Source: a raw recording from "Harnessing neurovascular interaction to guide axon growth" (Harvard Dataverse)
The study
The authors grow microvessels from human brain endothelial cells (hCMEC/D3) and human brain pericytes in a collagen/hyaluronan gel inside a microfluidic device, as part of work on spinal cord repair. No neurons or axons are described in this assay.

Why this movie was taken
It is one of many stage positions recorded in a barrier assay, in which 4-kDa FITC-dextran is perfused through the gel, outside the vessels, with or without thrombin. The file name indicates culture without flow and names no thrombin; the paper gives day 5. Pump rate and perfusion onset are unrecorded. Grey is 488 nm fluorescence: GFP pericytes (bright cells) and dextran (diffuse) share this channel; endothelial cells are unlabelled. Anything that keeps dye out would look darker than dyed gel. One confocal plane, 72 frames, 60 s apart: frames 1-60 cover 0-59.0 min and frames 61-72 cover 65.3-76.4 min, with a pause between. Shown size 768 px, smoothed and shrunk from 1024 px (0.82 µm/pixel stated); fixed contrast, gamma 0.7. Not registered, so gel or focus drift can shift cells or take them out of the plane. The field was not chosen for content and need not contain a lumen.

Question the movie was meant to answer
How does dextran fluorescence change over time in the gel and inside any vessel lumens in this field?

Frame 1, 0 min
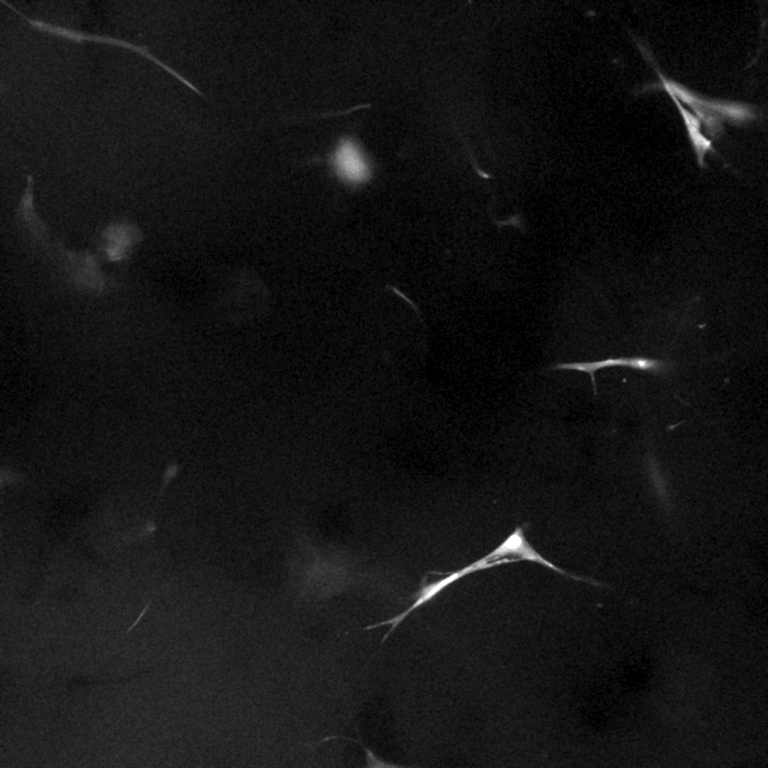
This gel holds a simplified brain microvessel wall: endothelial cells, unlabelled here, that can assemble into tubes, and GFP-expressing pericytes that in vivo wrap capillaries and help tighten endothelial junctions. Dextran of 4 kDa is small enough to diffuse through the hydrated collagen/hyaluronan mesh, probably crossing a field this wide (roughly 840 µm) within tens of minutes. It should enter cells poorly, so its main way into a sealed lumen is between endothelial cells. Because it arrives from the gel side, an intact barrier would leave the lumen darker than its surroundings, and a leaky one would let it fill. Thrombin, which loosens endothelial junctions in other work, is not named for this recording.

At the start, the pericytes dominate the signal. Several are spread and branched, extending long thin processes into the matrix, as adherent mesenchymal cells do; one rounded, blurred body probably lies partly outside the plane. The gel is only faintly fluorescent, slightly more so toward the lower left, which could be early dextran, out-of-focus GFP or uneven illumination. A few vague darker patches have no clear wall, and with so little dye around them they cannot be called lumens. Pericyte shape alone does not reveal a vessel either.

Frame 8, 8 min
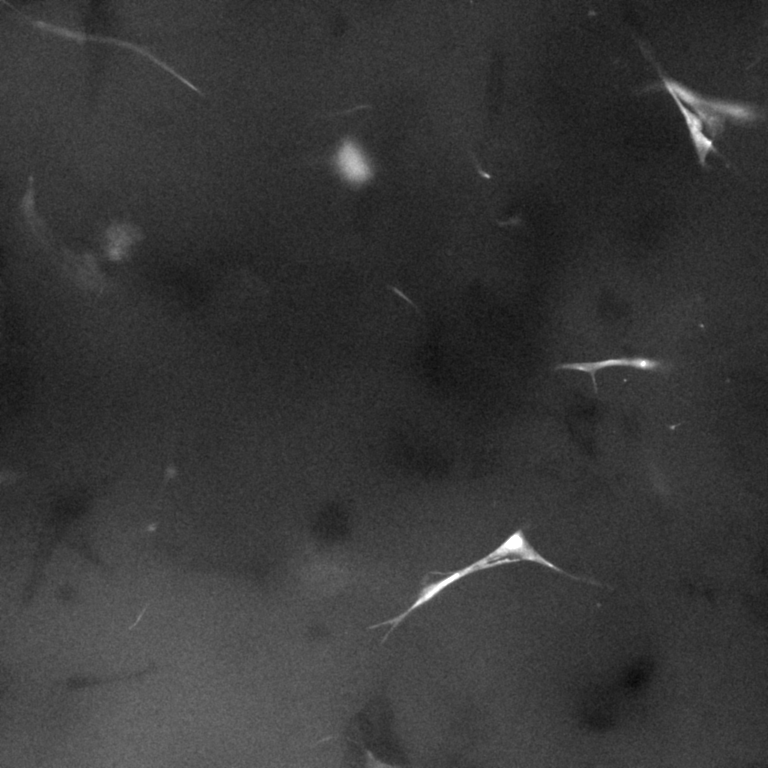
Dextran is loading the gel. The matrix brightens steadily from the first minutes across the whole field, most strongly at the lower left, so dye is probably arriving from that side or from below, by diffusion with perhaps some flow through the mesh. That makes early dextran the likelier cause of the faint initial gradient there.

The dye now reveals bodies that exclude it. Several of the vague dark patches have sharpened in place into silhouettes: a branched one with tapering arms at the lower left, a slender spindle below it, and rounded ones elsewhere. Their shapes and sizes suit individual unlabelled cells, probably endothelial cells or GFP-negative pericytes, whose membranes keep dextran out. None shows a wall around a separate interior, so they say nothing yet about junctional barrier. The broad, soft-edged dark zone mid-field could be out-of-plane cells or gel still filling.

The bright pericytes hold shape and position; fainter ones mainly lose contrast against the dyed gel.

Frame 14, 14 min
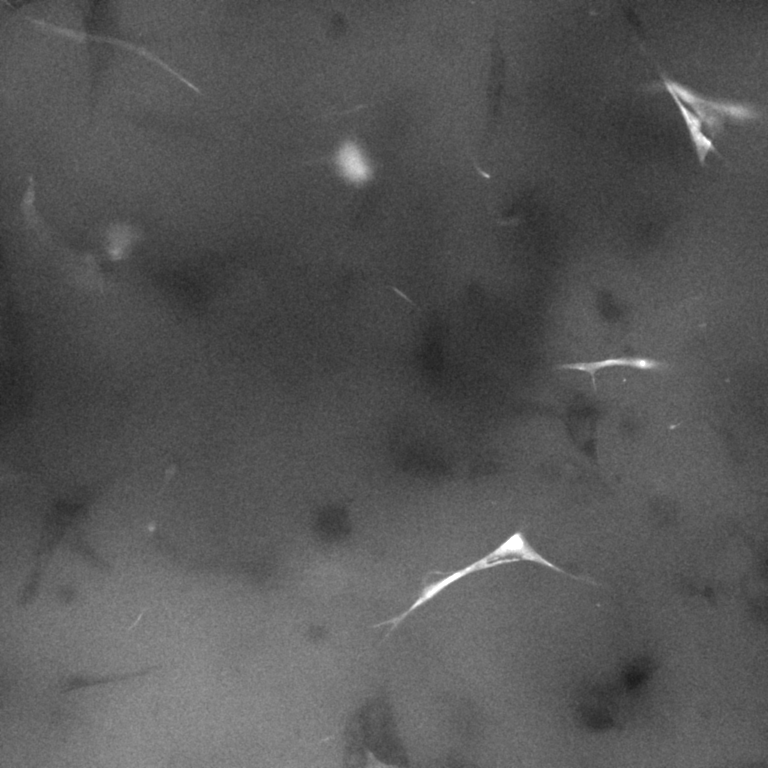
Dextran keeps loading the gel with no sign yet of a plateau: the lower left gains as fast as before, and the upper and right-hand gel gains faster than it did. The lower left still leads, with the middle and far left edge dimmest. The broad mid-field zone brightens too, holding just under half the brightness of the gel to its right, so it behaves neither like a sealed lumen nor like gel that dye reaches late; cells or other dye-excluding material just outside the plane are likelier.

The dyed matrix now outlines more unlabelled cells, including a slender one near the top and a small rounded one above the mid-right pericyte. Just below that pericyte, a dark rim borders a paler centre. This revises my earlier view that no silhouette had an interior, but it could be gel between cell processes, a thin part of one cell, or a small lumen already containing dye; one plane cannot decide.

The bright pericytes hold their shape. Their finest processes fade against the dye, with no clear retraction.

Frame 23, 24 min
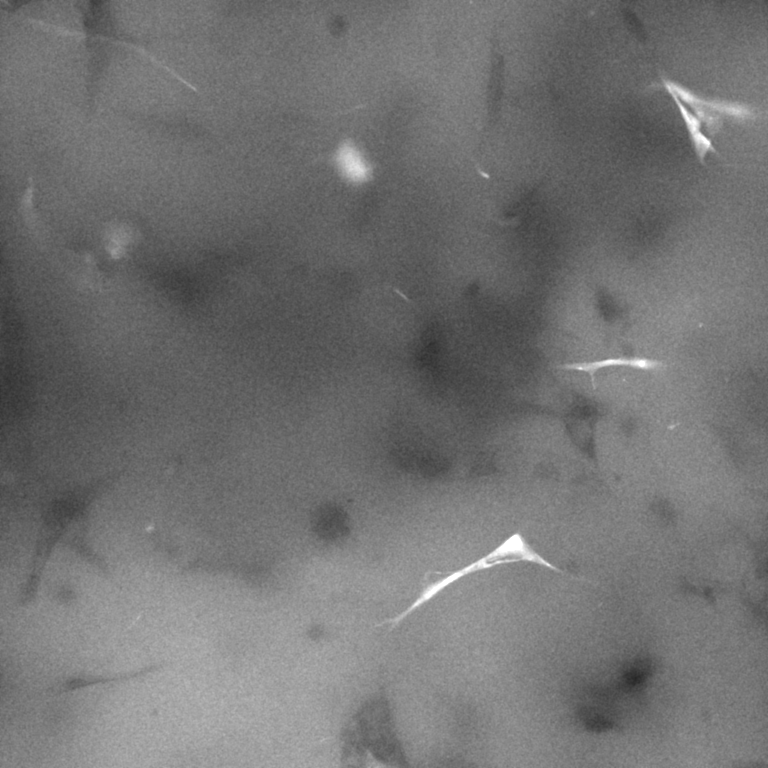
Dextran is still loading the gel without a plateau, but the pace has begun to ease: the lower left and the mid-field now gain about a third less per minute than before, the right only slightly less. Supply is probably starting to balance spread, first on the side where dye arrived first. The mid-field zone stays at about half the brightness of the gel to its right, and its right edge has stayed put as both sides brightened. Dye this small should blur such a gradient, some 35 µm wide, in open gel within a minute or so. I therefore favour a fixed cause over slow filling, such as dye-excluding cells or a vessel just outside the plane. The edge seems too abrupt for uneven illumination, though its soft outline cannot settle the cause.

The unlabelled cells keep their shapes and stay darker than the gel. They lighten, but in a nearly fixed proportion to the gel, which fits dyed gel above and below them rather than uptake. The dark-rimmed body below the mid-right pericyte shows a thin side arm, and its pale centre brightens with the gel. That fits a branched cell or gel between processes better than a sealed lumen, though a leaky one remains possible.

The pericyte bodies show no clear movement, while their finest processes go on fading as the dye rises.

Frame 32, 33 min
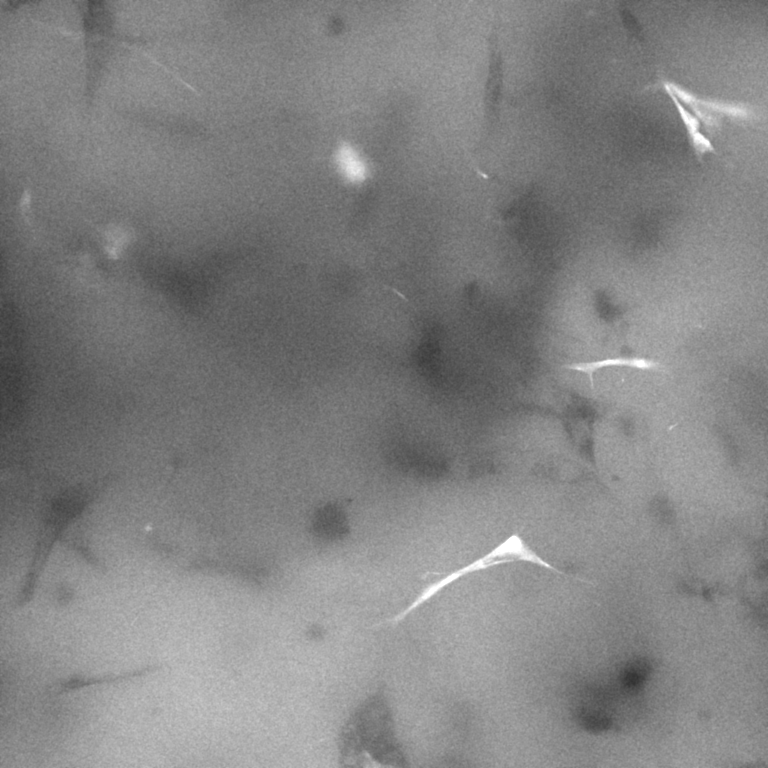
Dextran is still entering the gel, but clearly more slowly: the lower left gains at about half its previous rate, while the upper left and the matrix around the mid-right pericyte have slowed less. The mid-field zone gains dye in the same proportion as its bright neighbour, and its right edge has held its place for another nine minutes, which further favours a fixed cause over a passing diffusion front.

The unlabelled cells still exclude dye, and the one at the upper left now stands out more strongly. The thin pericyte process crossing it has faded further. Since the start, faint and bright pericyte processes have lost similar amounts of contrast for a given rise in dye, so the rising dextran is probably hiding their GFP: a process that excludes dye replaces some of the glow around it. The upper-right pericyte does change shape. The left point of its forked lower end recedes by about 5 µm while the neighbouring point stays sharp, which suggests a small local retraction, although a tilt out of the plane could look the same. The other bright pericyte bodies keep their shapes.

The dark-rimmed body's pale centre still tracks the gel. No cell-lined lumen is identifiable, so this interval reports gel loading rather than barrier function.

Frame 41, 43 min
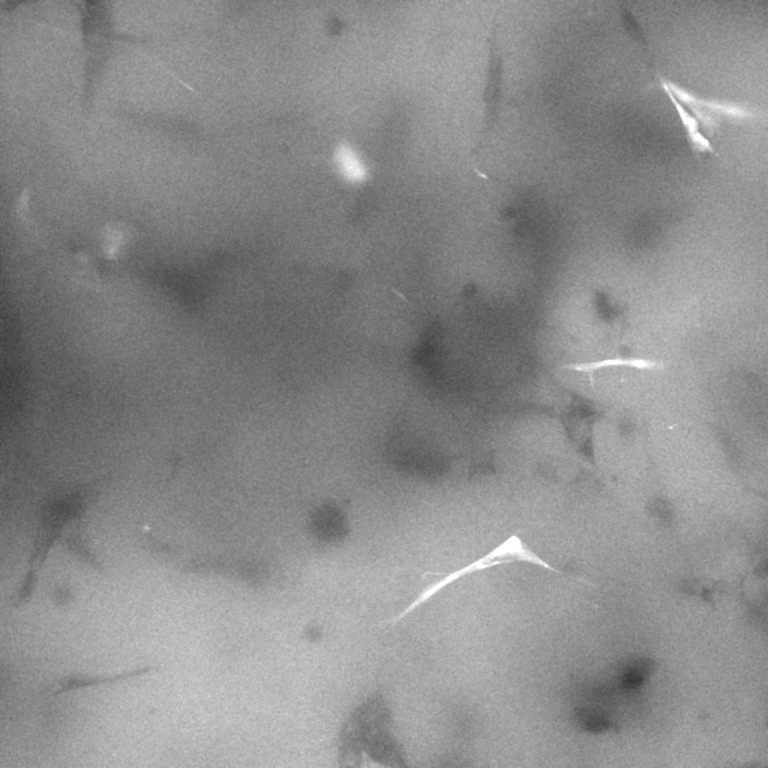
Dextran is still loading the gel, but less evenly. The matrix on the right and upper left gains about 12%, the lower left only about 6%, so the side that filled first is nearing a plateau first. The mid-field zone rises in step at about half the brightness of the gel to its right, and its edge stays put, so a fixed obstruction remains likelier than a moving front.

Dye is also changing which cells can be seen. The upper-right pericyte's upward arm, faintly GFP-positive at the start, now shows as a dark tail joining the cell to the silhouette above it. Some silhouettes are therefore probably weakly GFP-positive pericytes whose signal the dyed gel now exceeds. The upper-left pericyte process fades further as the dye rises. The left point of the upper-right pericyte's lower end is smaller again while its right point persists, which supports local retraction over a random focus change. Far-left cells have shifted outward by about 3 µm since 22 min, more than those at the right, so the gel itself is probably creeping.

The dark-rimmed body now looks like a triangular cell with a paler middle, probably a thin or partly out-of-plane region. It shows no clear continuous wall, so barrier function remains untested here.

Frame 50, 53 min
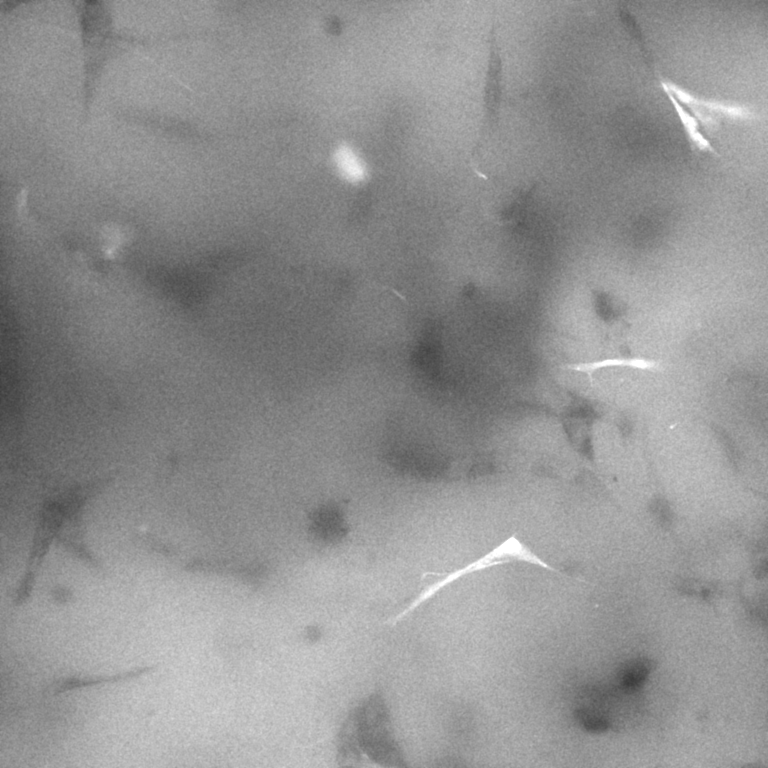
Dextran loading is now slow. The gel around the mid-right pericyte and across the upper right gains about 8% in nine minutes and the lower left about 4%, so this plane is approaching a balance with its dye supply without having reached it. The mid-field zone stays dim behind the same right edge, still at about half the brightness beyond it, which further supports dye-excluding material above or below the plane over slow filling.

The unlabelled cells still stand out dark after about 49 minutes, in nearly the same proportion to the gel as before, so their membranes are probably intact and uptake is small. The rounded cell left of the lower pericyte keeps its compact outline. The upper-left cell's side arm looks clearer as the GFP-positive process crossing it sinks below the dye's brightness, so it need not be a new protrusion.

The lower pericyte's left arm now loses more signal than the dye alone should hide, and the upper-right pericyte's forked lower end has narrowed further. Gradual retraction or a slow tilt out of the plane would explain both; GFP bleaching could add to the dimming. The cell bodies hold their places apart from the creep of the gel.

No cell-lined lumen has appeared, so junctional leak remains unmeasured here.

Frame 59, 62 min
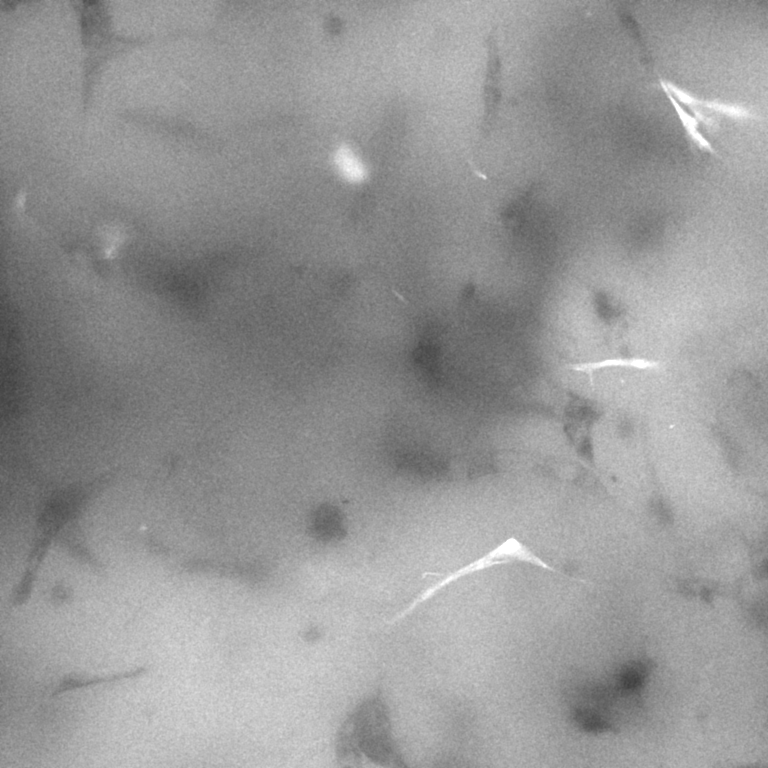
Dextran moves closer to a balance with its supply in this plane: over nine minutes the gel around and right of the mid-right pericyte gains about 6% and the lower left about 3%. By the recorded schedule this is about 58 min, just before the pause. The mid-field zone keeps its dimness and its right edge, so near-balance has not erased it, again favouring a fixed cause.

The unlabelled cells remain dark in a steady proportion to the gel, showing no obvious dye entry. The rounded cell left of the lower pericyte and the branched cells largely keep their outlines.

The pericytes' outer ends are what change. The lower pericyte's left arm goes on losing GFP signal although the dye has nearly stopped rising, and the upper-right pericyte's lower end, forked at first, is now close to a single point. The loss runs one way, which fits slow retraction or a steady tilt out of the plane, perhaps with some bleaching, better than focus jitter.

The dark-rimmed body keeps its paler middle, which brightens in step with the gel on either side, as expected of a thin or branched cell or of a space open to the gel. Barrier function remains untested.

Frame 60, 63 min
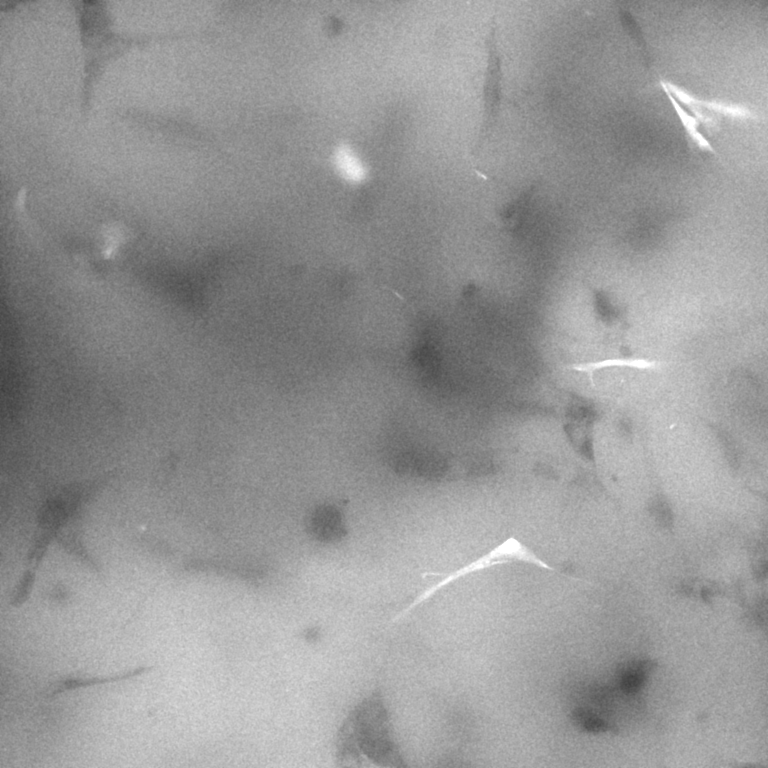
The system does not visibly change over this one-minute step. Dextran does not measurably rise in any region, the mid-field zone keeps its right edge, and the unlabelled cells, the dark-rimmed body and the pericytes keep their outlines. Steadiness over one minute fits slow loading near balance, but so brief an interval tests it only weakly. It also shows that no sudden focus shift or cell movement happens here, so the slower loss of pericyte process signal is a gradual trend. Barrier function remains untested.

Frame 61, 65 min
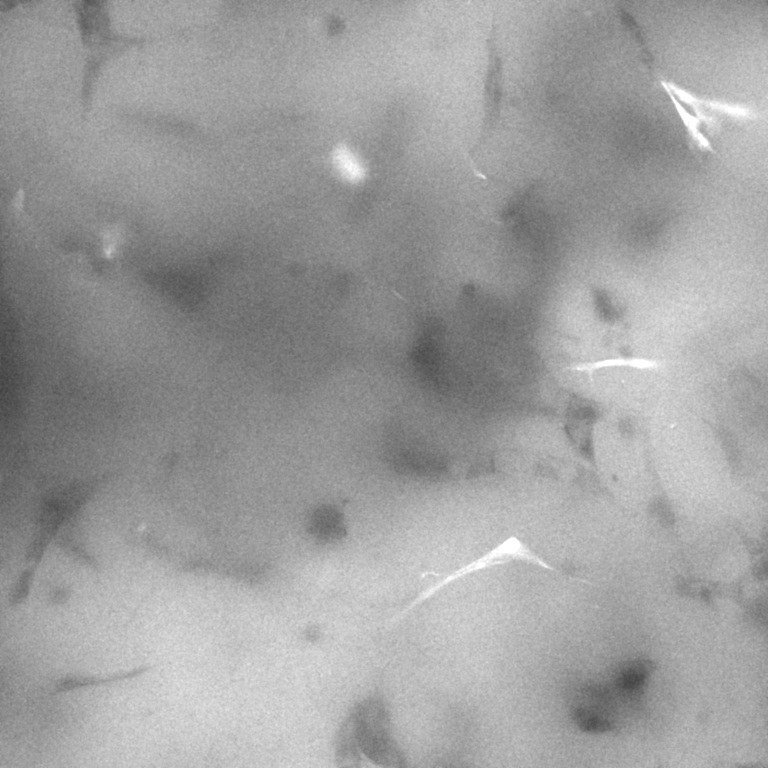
Dextran has risen across the whole field, by about 5% at the lower left and 8% on the right, during the roughly six-minute pause between these two frames. That is about twice what the preceding rate would have added, so supply evidently continued and perhaps quickened while imaging was off. A change in the optics is a less likely cause, because the blurred round GFP-positive cell did not brighten over the gel, but a small focus change cannot be excluded. Balance was therefore near but not complete. The mid-field zone gains in the same proportion and keeps its right edge.

The lower pericyte's left arm dims further across the pause, losing about a fifth to a third of its remaining signal along its outer length while the cell body stays bright. That is more than the added dye should hide and fits retraction or a tilt out of the plane. The unlabelled cells keep their outlines. The lower-left branched cell still shows the pale gap in its arm that it has had for tens of minutes, so it is a stable feature of the cell rather than remodelling.

The unlabelled cells still exclude dye, and no cell-lined lumen is identifiable.

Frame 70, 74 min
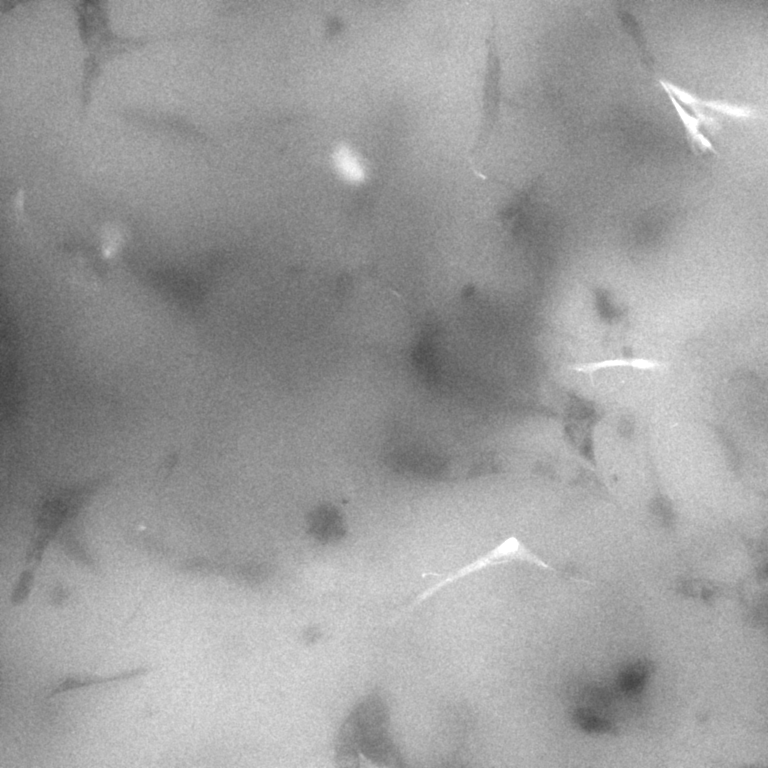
Dextran has stopped rising in this plane. Over about nine minutes no region gains, and several lose 1-2%, so supply and spread now match, or the supply has been cut back; slight bleaching could also hide a small gain. The change from a 5-8% rise across the pause to none afterwards is abrupt for simple filling, but the perfusion record is missing. The mid-field zone stays dim behind the same right edge, still favouring a fixed cause.

The lower pericyte's left arm goes on dimming, and the visible end of this long process now lies a few tens of micrometres short of its earlier tip. The loss is graded along the arm, with no clear receding point, while the body stays bright. A slow tilt out of the plane or thinning is therefore at least as likely as retraction. The other pericytes and the unlabelled cells keep their outlines, including the rounded cell and the branched cell with a pale gap in its arm.

The unlabelled cells still exclude dye. No cell-lined lumen is identifiable, so the field reports gel loading, and barrier function remains untested.

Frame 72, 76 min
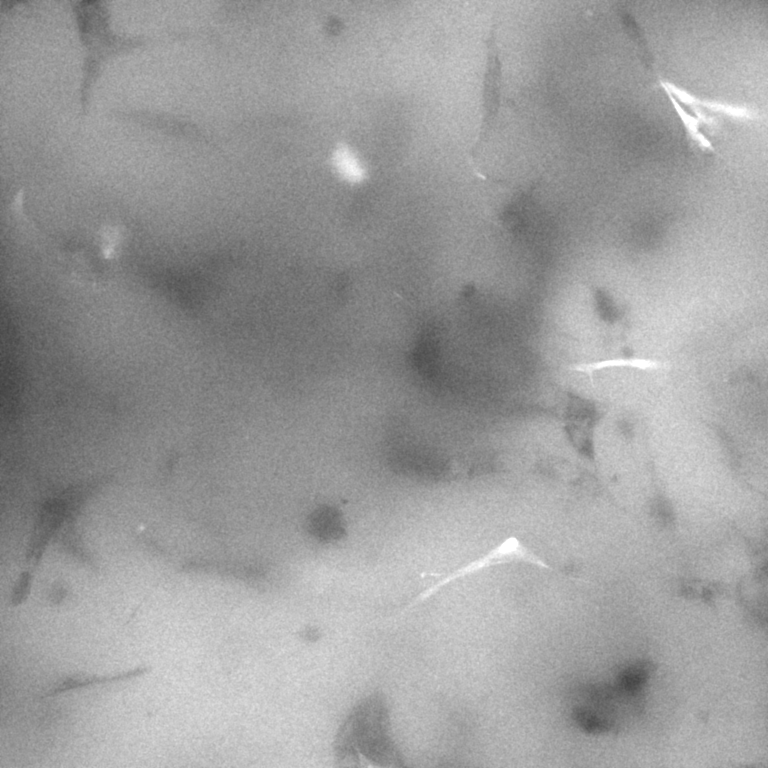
Dextran shows no net gain anywhere in this last short step, so the gel ends with supply and spread roughly balanced in this plane. The mid-field zone is still dim behind the same right edge, at about half the brightness beyond it, and its cause remains unresolved.

The cells do not measurably change over these two minutes. The mid-right pericyte keeps its short downward spur, the lower pericyte its bright body, dimmed left arm and faint right-hand process, and the rounded cell its outline. With both gel and cells steady, nothing here suggests rapid protrusion or a sudden focus shift.

After 76 minutes the unlabelled cells still exclude dye, in nearly the same proportion to the gel as at about half an hour, suggesting intact membranes. Without an identifiable cell-lined lumen, this field records how dextran fills the gel, but cannot show whether endothelial junctions are tight or leaky.

